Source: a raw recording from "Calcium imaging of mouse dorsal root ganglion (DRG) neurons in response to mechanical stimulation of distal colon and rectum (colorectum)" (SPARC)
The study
The authors record dorsal root ganglion (DRG) neurons ex vivo, with the colorectum still attached, to characterise colorectal afferents' responses to mechanical and chemical stimuli and map them across ganglia.

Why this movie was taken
It is one of many recordings, collected by ganglion, focal layer and stimulus. It shows the T13 DRG of mouse 20200206 (female, 16.7 weeks, saline group). The stimulus, inferred from the file name, is probably graded colorectal distension (15 to 60 mmHg steps); onset times are not recorded. VGLUT2 neurons express GCaMP6f (brighter when calcium rises); widefield. Only a small share of a ganglion's neurons serve the colon. Top: fluorescence as deposited, reduced in size. Bottom: same field, aligned, each spot's rise over its baseline relative to its surroundings (black none, white 4%), lightly smoothed in space and time. It hides whole-field changes; focus shifts, movement or debris can light it up, and rings or crescents are probably dust. 175 frames, 0 to about 35 s (timed from the mouse's other recordings), one in 12 of 2100 kept, so brief events may be missed. Scale not recorded.

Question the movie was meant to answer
Do any neurons in this ganglion change their calcium signal during the recording, and if so which, when and for how long?

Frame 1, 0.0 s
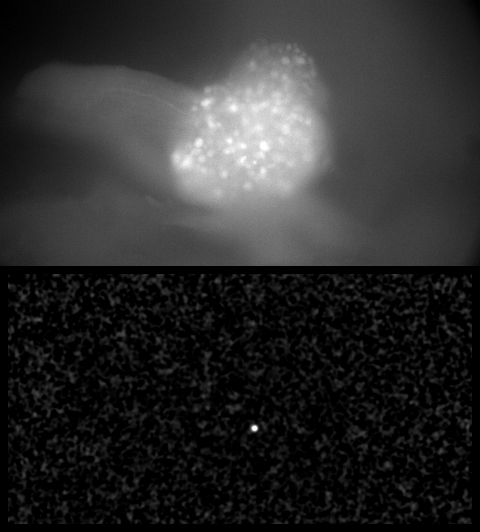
The T13 ganglion holds the cell bodies of sensory neurons, each sending one axon branch to peripheral tissue and another to the spinal cord. Here it is the bright, rounded swelling, packed with somata, with a paler nerve or root running from it. Most VGLUT2 neurons are glutamatergic afferents, including many nociceptors and mechanoreceptors. Normally, stretch opens mechanosensitive channels in endings in the colon wall, and spikes travel to the ganglion and invade the soma. Calcium then enters through voltage-gated channels and GCaMP6f brightens. The probable distension tests which few somata are wired to the colon and how strongly pressure drives them.

One cell already has raised calcium: a compact signal stands far above baseline in the central-lower part of the ganglion, matching a small bright cell there, only about half as wide as a typical soma in this field. It is probably a small-diameter neuron. The remaining somata show only noise-level change. Their varied resting brightness probably reflects GCaMP level, depth and focus as well as calcium, so it does not identify active cells.

Because the signal is present at the first frame, its onset is unseen. It could be spontaneous firing, the tail of an earlier response or a stimulus already under way; one frame cannot separate these, nor exclude a speck of debris, which its small size keeps open. Its decay should help.

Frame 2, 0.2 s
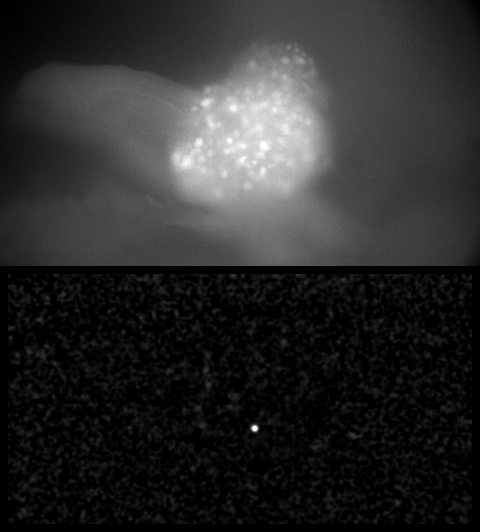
The same neuron in the central-lower part of the ganglion still holds raised calcium, and no other soma has clearly joined it. Its signal keeps its compact, soma-like outline and place. Because it fills the top of the 4% display range in both frames, a small rise or fall would not show.

Persistence over 0.2 s does not distinguish continued firing from slow recovery. In other neurons, somatic GCaMP6f signals commonly outlast the spikes by several hundred milliseconds or more, since the large cell body must pump out or sequester its calcium and the indicator must release it. A fixed bright speck would also look the same so far.

The faint patches near the ganglion's nerve-side edge barely exceed the background flicker and could be slight tissue movement, so they are not evidence of activity. Nothing here yet resembles recruitment of a group of afferents by distension.

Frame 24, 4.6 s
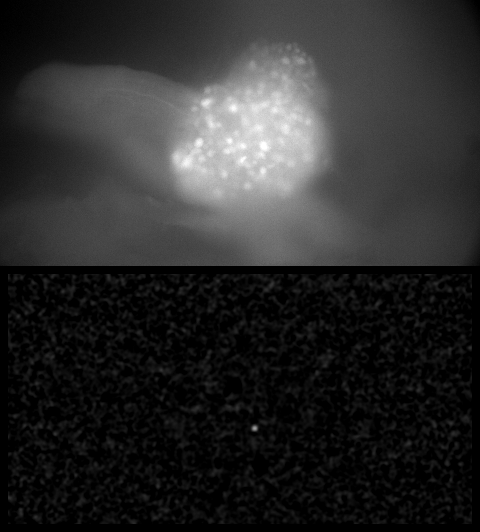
The first neuron is clearing much of its calcium. Its GCaMP6f signal leaves the display ceiling after about 1.6 s and falls until about 3.5 s, to roughly 40% of the range. In the unclipped fluorescence this is less than half of its starting rise. The signal then steps up at about 4.0 s and stays at roughly 60-70% of the range to 4.6 s, so firing has probably already picked up again.

The decline, in a cell that stays in place and keeps its width, makes a fixed speck or a drifting one less likely and fits a response that began before recording. Firing probably slowed, letting membrane pumps, the ER and mitochondria lower calcium. The incomplete recovery could mean continued low-rate spiking or slow release of calcium from mitochondria, known in other DRG neurons after strong loads.

A second neuron, in the upper, far-side part of the ganglion, also responds briefly: a weak soma-sized signal, about 30% of the range, appears at about 1.2 s and is gone within a second. In other DRG somata a single spike gives a GCaMP6f transient that recovers in 1-2 s (PMC6513768), so this is probably one or a few spikes. No group of afferents rises together, so there is still no sign of distension recruiting them.

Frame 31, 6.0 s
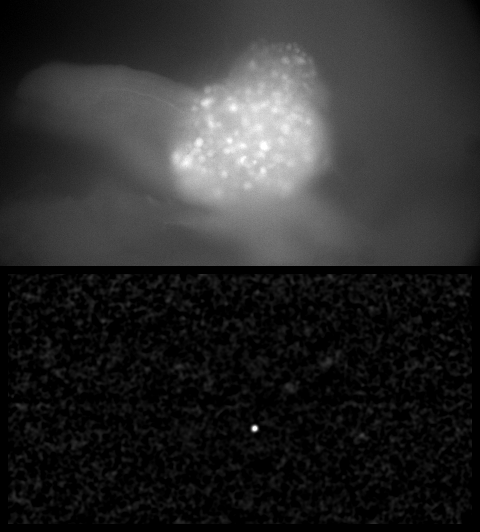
The first neuron is loading calcium again, so it probably sped up its firing. From about 60-70% of the display range at 4.6 s its GCaMP6f signal climbs steadily, reaches the display ceiling by about 5.2 s and remains there to 6.0 s. The step up at about 4.0 s now looks like the start of this rise.

In other neurons a single spike lifts GCaMP6f within tens of milliseconds. A climb over several hundred milliseconds therefore suggests a train of spikes whose calcium entry adds up faster than it is cleared, although smoothing also slows the trace. Release from internal stores could add to it. Neighbouring somata do not brighten with it, which argues against a focus shift.

A fall and regrowth in one cell fits bursting, spontaneous or stimulus-driven. A soma nearer the middle of the ganglion also edges up in the raw fluorescence at about 5.8-6.0 s, still too weakly to stand out in the change map, so it is only a hint of a second active afferent. Faint patches toward the ganglion's far side, some beyond its edge, barely exceed flicker.

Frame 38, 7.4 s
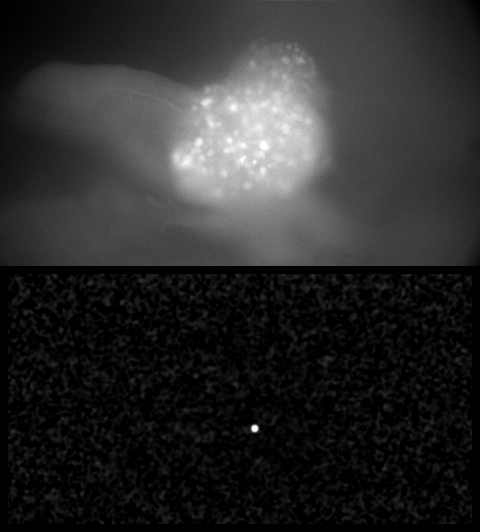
The first neuron goes on accumulating calcium, so it is probably still firing, and its second episode of raised signal has now lasted more than 2 s. Its GCaMP6f signal stays at the display ceiling, but the saturated core widens between 6.0 and about 7.2 s. In a cell of fixed size, a wider clipped core most likely means that the hidden peak has grown, not that calcium has spread. The small cell at this spot also looks a little more distinct in the raw fluorescence, where its rise grows by about half.

One brief burst would probably be decaying by now, as the first episode did within a few seconds. A sustained rise therefore favours repeated spiking that keeps calcium entry ahead of clearance, with store release still possible.

Two more neurons have begun to load calcium. The raw fluorescence of the mid-ganglion soma and of a broader soma at the ganglion's lower margin rises slowly through 6-7.4 s, and by about 7.2 s the mid-ganglion one shows faintly in the change map. Such overlapping starts are the earliest hint of a shared drive, though coincident spontaneous firing would look the same.

The faint patches toward the ganglion's far side fade into flicker by 6.8 s, which supports not counting them as responses.

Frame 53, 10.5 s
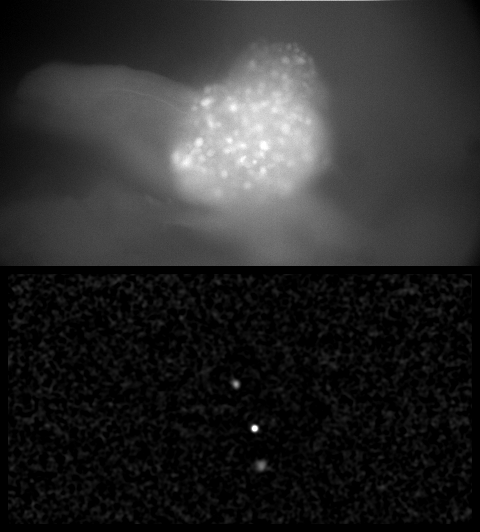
The mid-ganglion and lower-margin neurons go on building up calcium alongside the first, so several afferents are now active together. Both stand out in the change map from about 8.0 s, a second or two after their slow rises began, and brighten unevenly to about 60% and just under half of the display range by 9.7-10.5 s. Gradual build-up probably reflects repeated spiking in which calcium entry outpaces clearance; in other DRG somata GCaMP6f transients start to sum above about 0.5 spikes per second (PMC6513768). The lower signal is broader and softer, as expected from a soma below the focal plane, so its smaller rise need not mean weaker firing.

The upper, far-side neuron responds again, in the same place as at 1.2 s: a weak signal appears at 8.0 s and fades over about a second, probably one or a few spikes.

Overlapping onsets in separated cells suggest a common drive, such as a pressure step reaching their endings; coincident spontaneous firing remains possible. Movement is less likely, since most bright somata stay dark in the change map. The first neuron remains clipped, but its raw fluorescence peaks near 7.8 s and eases slightly to a plateau by about 9 s.

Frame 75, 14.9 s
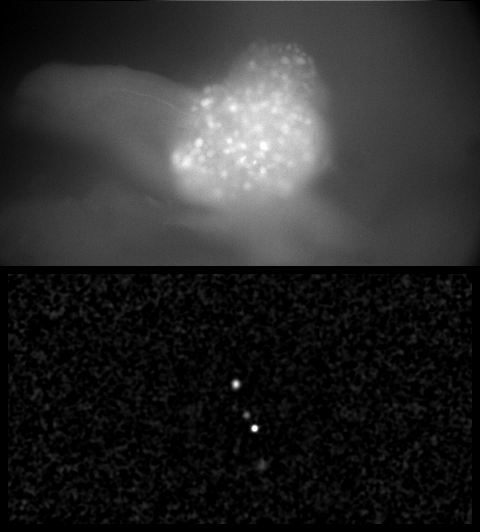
The active neurons are now diverging, so any shared drive is not controlling them all alike. The mid-ganglion neuron keeps accumulating calcium, rising unevenly from about 60% of the display range to near the ceiling by 14.1-14.9 s, so it probably fires on. The lower-margin neuron wanes from about 12.7 s, dips near 13.7 s, recovers partly at 14.1-14.5 s and ends at about a quarter of the range. Averaged over a second, it has lost only about a fifth of its rise, so its spiking has probably slowed rather than stopped. The modest but opposite trends argue against a focus shift and weaken, without excluding, my suggestion of a common pressure step. The two cells' rapid fluctuations also do not match, so they are not simply following the same spike train. Sustained pressure could still give this pattern if one ending adapts faster.

A fourth neuron, between the mid-ganglion cell and the first, emerges weakly at about 13.5 s and strengthens to nearly half range by 14.9 s. It could be a higher-threshold afferent reached by rising pressure, or be firing spontaneously. Cross-excitation from an active neighbour, known in other DRGs, is also possible. The first neuron remains at the ceiling, now for almost 10 s, favouring repeated firing over one burst.

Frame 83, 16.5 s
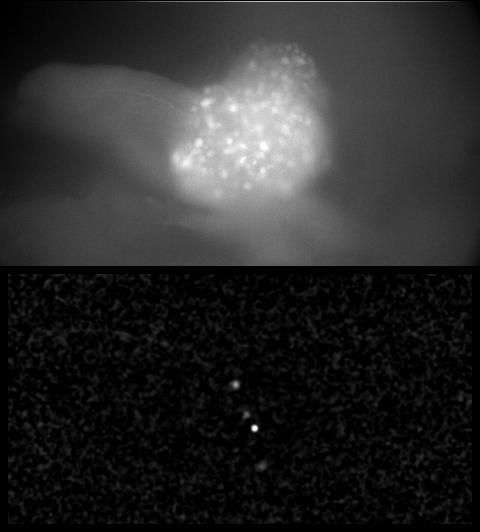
The mid-ganglion neuron has stopped accumulating calcium and is partly clearing it, probably because its firing slowed. Its GCaMP6f signal stays near the display ceiling until about 15.1 s, dips by 15.5 s, partly recovers by 15.9 s, then falls to roughly 60% of the range by 16.5 s. This uneven, incomplete decline would fit intermittent spikes topping up calcium as pumps and stores remove it; an adapting ending could fire this way, as could a spontaneously active cell.

The first neuron also begins to lose calcium. Its centre is still at the ceiling, but from about 15.3 s the saturated core shrinks and its raw fluorescence falls, so the long bout of firing is probably slowing.

The lower-margin neuron has stopped waning and is slightly brighter, perhaps from continued low-rate spiking. The fourth neuron reaches about half range near 16 s and slips back a little, so its rise has not developed into a strong response.

A faint streak along the nerve's edge and lopsided soma signals at 16.5 s suggest slight tissue movement, so the smallest changes are uncertain. No new neuron clearly joins, so there is no fresh recruitment to suggest another pressure step.

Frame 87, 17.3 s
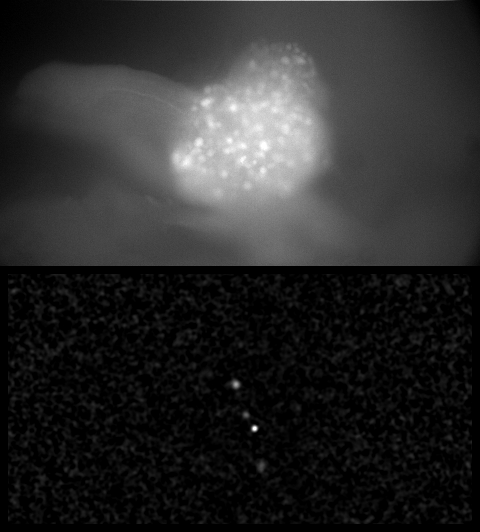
The first neuron keeps losing calcium while the other three active cells hold theirs roughly steady. Its centre stays clipped, but the saturated core shrinks further and by 17.3 s its raw fluorescence is about a third below its plateau, so clearance is now clearly winning over entry.

The mid-ganglion neuron has stopped falling: after its drop at 16.5 s its GCaMP6f signal rises again to about 80% of the display range around 16.7-16.9 s and is back near 60% at 17.3 s. If firing had ceased, pumps and stores would probably have lowered it further over 0.8 s, so continued spiking at a reduced rate is likely, although slow mitochondrial release could also prop it up. The fourth and lower-margin neurons stay weak and nearly level.

The faint streak along the nerve's edge is gone by 16.9 s while all four somata keep their signals, which supports a passing tissue shift there and calcium, rather than movement, in the cells. No other neuron clearly joins, so nothing here marks a new pressure step.

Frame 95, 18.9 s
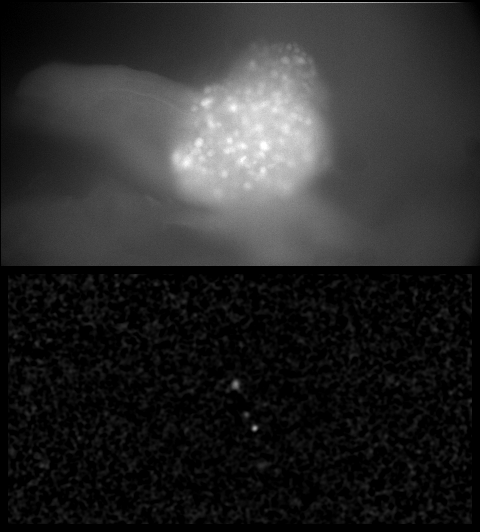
The first neuron's decline comes into view as it goes on clearing calcium, so its long bout of firing has probably slowed or ended. Its GCaMP6f signal, at the display ceiling since about 5.2 s, drops below it at about 17.9 s and dims to roughly two-thirds of the range by 18.9 s. The episode therefore kept it at or above the ceiling for more than 12 s. The fall is smooth and slow, with the unclipped rise taking about 3 s to halve from 15.3 s. In other DRG somata GCaMP6f recovers within 1-2 s of spikes (PMC6513768), so firing probably tapered off rather than stopping at once, or stores released calcium slowly.

The lower-margin neuron fades from 17.5 s and is barely above flicker in the change map by 18.9 s, as expected if fewer spikes remain to offset pumps and stores. The mid-ganglion neuron falls only slightly, to about half range, and the fourth stays weak.

Waning in at least two cells could mean a shared drive is easing, such as falling pressure or adapting endings, but their declines start about 2 s apart, so independent bursts ending remain possible. No new neuron clearly joins.

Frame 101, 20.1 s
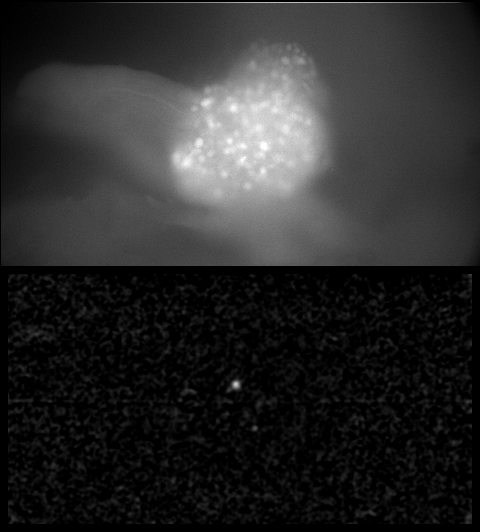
The neurons are diverging again: the first continues to clear its calcium while the mid-ganglion neuron loads more. The first neuron's GCaMP6f signal fades from about two-thirds of the display range to roughly a third over 1.2 s, without a visible rebound, as expected if few spikes remain and pumps and stores are removing the load. The fourth neuron sinks toward the flicker by about 19.5 s, and the lower-margin neuron is also no longer distinguishable in the change map, although its raw fluorescence stays above its starting level.

The mid-ganglion neuron instead brightens gradually from about 19.3 s, from half to about three-quarters of the range by 20.1 s, so it has probably resumed faster firing, its second build-up. This weakens my suggestion that a shared drive is easing; independent bursting, or endings that adapt differently under the same pressure, fits better. A faint crescent toward the nerve side suggests slight tissue movement or dust, which could exaggerate small changes but less readily explains sustained, opposite trends in compact somata. No new neuron clearly joins.

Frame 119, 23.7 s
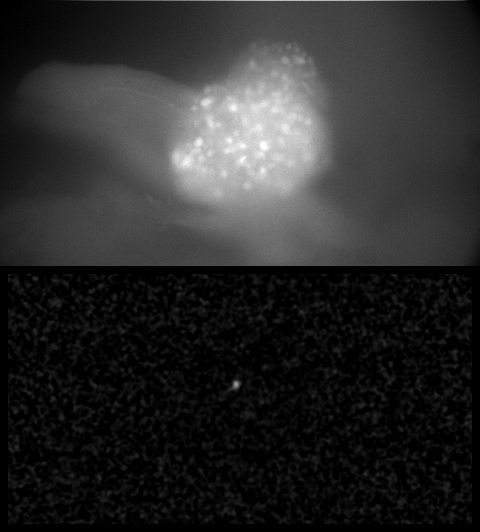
The mid-ganglion neuron completes its second calcium build-up while the first finishes clearing most of its load, leaving one strongly active cell. The mid-ganglion neuron's GCaMP6f signal reaches the display ceiling by about 21.3 s and stays near it until about 22.9 s, so entry probably outpaced clearance through repeated firing. It then drops to about 60% of the range by 23.7 s, probably as firing slowed; the crescent near the nerve side vanishes at the same moment, so a small tissue shift may exaggerate the abruptness, but the raw fluorescence falls too. A faint tail on this soma appears and disappears with the crescent, so it is probably dust or misalignment rather than an axon.

The first neuron sinks into flicker by about 21.3 s, without rebounding. This slow return supports spiking having largely stopped and makes a fixed speck very unlikely.

The upper, far-side neuron responds again: its weak, soma-sized signal returns in the same place at 22.9-23.3 s and is nearly gone by 23.7 s, like those at 1.2 and 8.0 s. A repeated brief transient in one soma is probably sparse firing of one or a few spikes. One neuron quiets as others fire on their own schedules, which still favours independent activity over shared pressure-driven recruitment.

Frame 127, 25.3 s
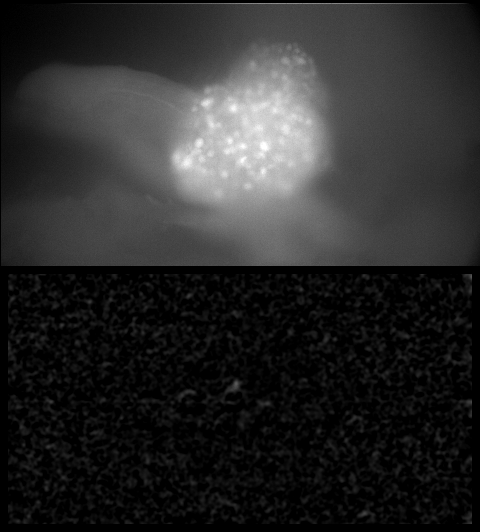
The mid-ganglion neuron keeps clearing calcium, probably because its second bout of firing has slowed or stopped. Its GCaMP6f signal shrinks and dims from about 60% of the display range at 23.7 s to about 40% by 25.1 s, gradually, as expected when pumps and stores outpace calcium entry.

The fourth neuron also fires again, weakly: a compact signal at its position emerges at about 24.1 s, reaches about 30% of the range at 24.5-24.7 s and is fading by 25.1 s, which suggests a short burst. An even fainter flicker at the first neuron's place around 24.1-24.3 s may be a spike or two, but it barely exceeds noise. These weak, near-coincident signals add little support for shared, pressure-driven recruitment.

At 25.3 s the tissue probably shifts: the mid-ganglion signal smears and arcs appear as the aligned field moves slightly, probably from dust on the optics. These arcs are not new responses. A colon movement or pressure step could tug the ganglion, but so could bath disturbance.

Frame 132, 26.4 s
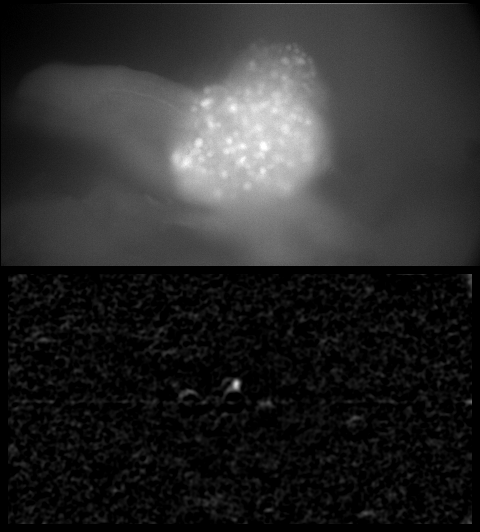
The mid-ganglion neuron is loading calcium again, probably through a third bout of repeated firing. Its GCaMP6f signal pulls together from the smear at 25.3 s into a compact soma by about 25.7 s, then climbs from about a third to about 80% of the display range by 26.1-26.4 s, as expected if calcium entry outpaces clearance over several hundred milliseconds.

The ganglion has also shifted and stays displaced: the arcs persist, and a straight line, probably a fixed camera pattern, crosses the field. One arc lies outside the ganglion, which supports dust rather than cell edges.

The second build-up also overlapped with a crescent, so movement or dust may inflate this rise. However, the soma keeps brightening after the arcs have largely settled, and its raw fluorescence rises by nearly as much as in the earlier bouts, which favours calcium. Colon movement could both tug the ganglion and excite this ending, but no other neuron clearly responds, so group recruitment remains unsupported.

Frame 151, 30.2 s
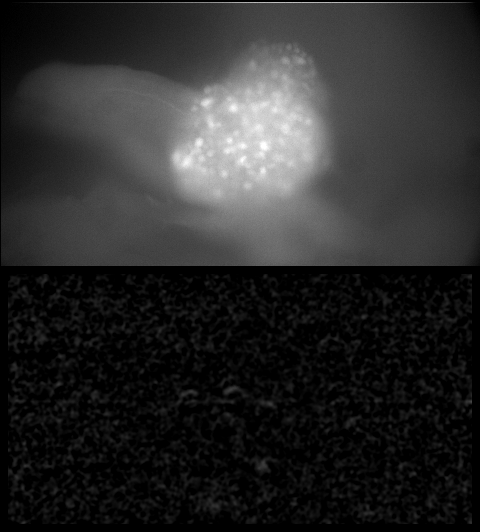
The mid-ganglion neuron clears its third calcium load, probably because its firing has slowed or stopped. Its GCaMP6f signal is still well over half the display range at 27.0 s, then dims progressively to about 40% by 28.2 s, and by about 29.0 s no compact soma signal stands out from the arcs around it. Such a gradual fall over roughly 2 s fits pumps and stores removing calcium with few new spikes to replace it. The arcs persist until 29.6 s, after the soma has largely faded, so the third rise was mostly calcium rather than displacement. Their weakening by 30.2 s suggests that the ganglion is settling back.

The upper, far-side neuron fires once more: its compact signal returns at about 27.2 s and fades by 28 s, at the same place as before and without an arc's shape. It is probably again one or a few spikes.

The lower-margin neuron, never fully back to its starting level, brightens slightly from about 28.2 s and is still faintly visible at 30.2 s. It may be firing at a slightly higher rate, but the change is near the limit of the noise and overlaps the shift. Separate bouts in individual cells still fit better than pressure recruiting a group.

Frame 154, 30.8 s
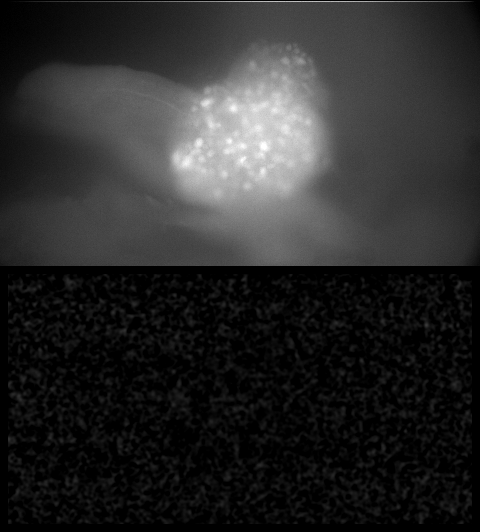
The ganglion falls quiet: for the first time in the recording, no neuron stands clearly out of the change map. The lower-margin neuron is the last to fade. Its weak, compact GCaMP6f signal outlasts the arcs, persists at 30.4 s, shrinks by 30.6 s and is close to flicker by 30.8 s. Outlasting the arcs makes displacement alone less likely and fits a few spikes whose calcium is now being cleared.

The quiet is not complete. In the raw fluorescence the lower-margin soma still holds about half of its peak rise and the mid-ganglion soma about a quarter, each centred on its cell. The change map's baseline probably absorbs this residue. Low-rate firing or slow release of calcium from mitochondria could keep it up. The first and fourth neurons show no rebound.

The arcs vanish between 30.2 and 30.4 s, so the ganglion probably returned to its original position after about 5 s displaced. No soma brightens on return, so this movement alone does not excite these cells. A brief pressure step that both tugged the ganglion and drove the mid-ganglion neuron, then ended, remains possible, but that cell had largely faded before the return.

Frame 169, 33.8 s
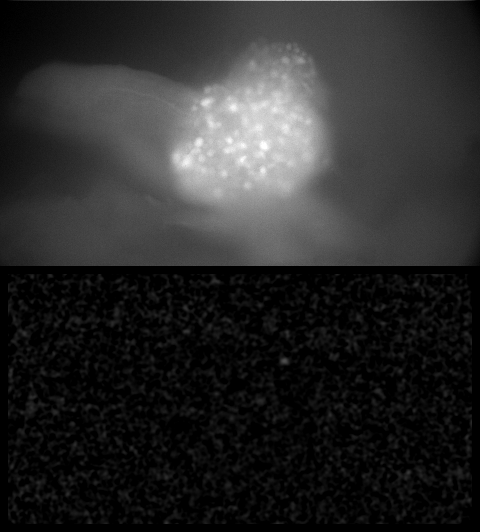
The ganglion stays nearly quiet for almost 3 s, then the upper, far-side neuron again fires, probably one or a few spikes. No soma rises clearly above flicker in the change map from 30.8 to 33.4 s. A compact, soma-sized GCaMP6f signal then appears at 33.6 s and stands at roughly a third of the display range at 33.8 s. Its appearance in less than about half a second fits a brief burst, faster than the mid-ganglion neuron's slow build-ups. No arcs or shifted edges accompany it, so displacement is an unlikely cause.

Brief signals of about the same size appeared at this spot near 1.2, 8.0, 23.1 and 27.4 s, so one soma fires sparsely, clearing its calcium between events. The intervals are irregular, from about 4 to 15 s, and none clearly lines up with the other cells' build-ups.

The first and fourth neurons remain quiet, while the small residual calcium in the mid-ganglion and lower-margin somata goes on draining. A lone response again favours independent firing over group recruitment, although a single distension-sensitive afferent remains possible.

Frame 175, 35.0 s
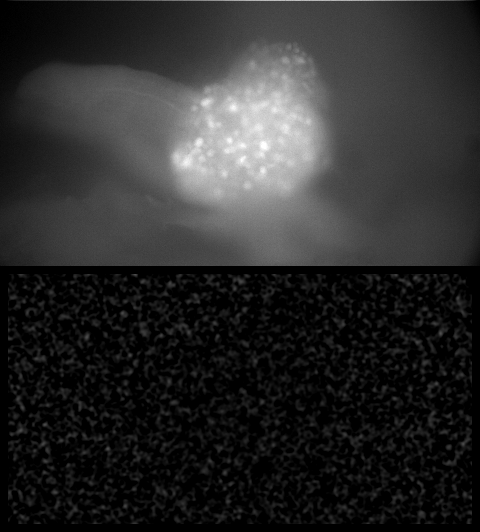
The upper, far-side neuron clears its small calcium load within about half a second, leaving the ganglion quiet as the recording ends. Its GCaMP6f signal is about as strong at 34.0 s, dims by 34.2 s and is lost in flicker by about 34.4 s. Persistence in place, then decay without a tissue shift, supports a real transient: probably one or a few spikes, whose small calcium load pumps and buffers remove quickly, unlike the mid-ganglion neuron's roughly 2 s recoveries. The lower-margin soma is back near its starting level in the raw fluorescence and the mid-ganglion soma close to it. The flicker is coarser across the whole field at 35.0 s, so it is noise, not activity.

Overall, a few neurons changed: the first until about 21 s, the mid-ganglion cell in three build-ups from about 6 to 29 s, the lower-margin cell from about 6-7 s, strongest until about 17 s, the fourth weakly from 13.5 to 19.5 s, and the far-side cell in five brief events. The mid-ganglion and lower-margin onsets overlapped, but their later timing and the scattered far-side events favour individual firing over group recruitment. Without stimulus times none can be confirmed or excluded as a colon afferent.

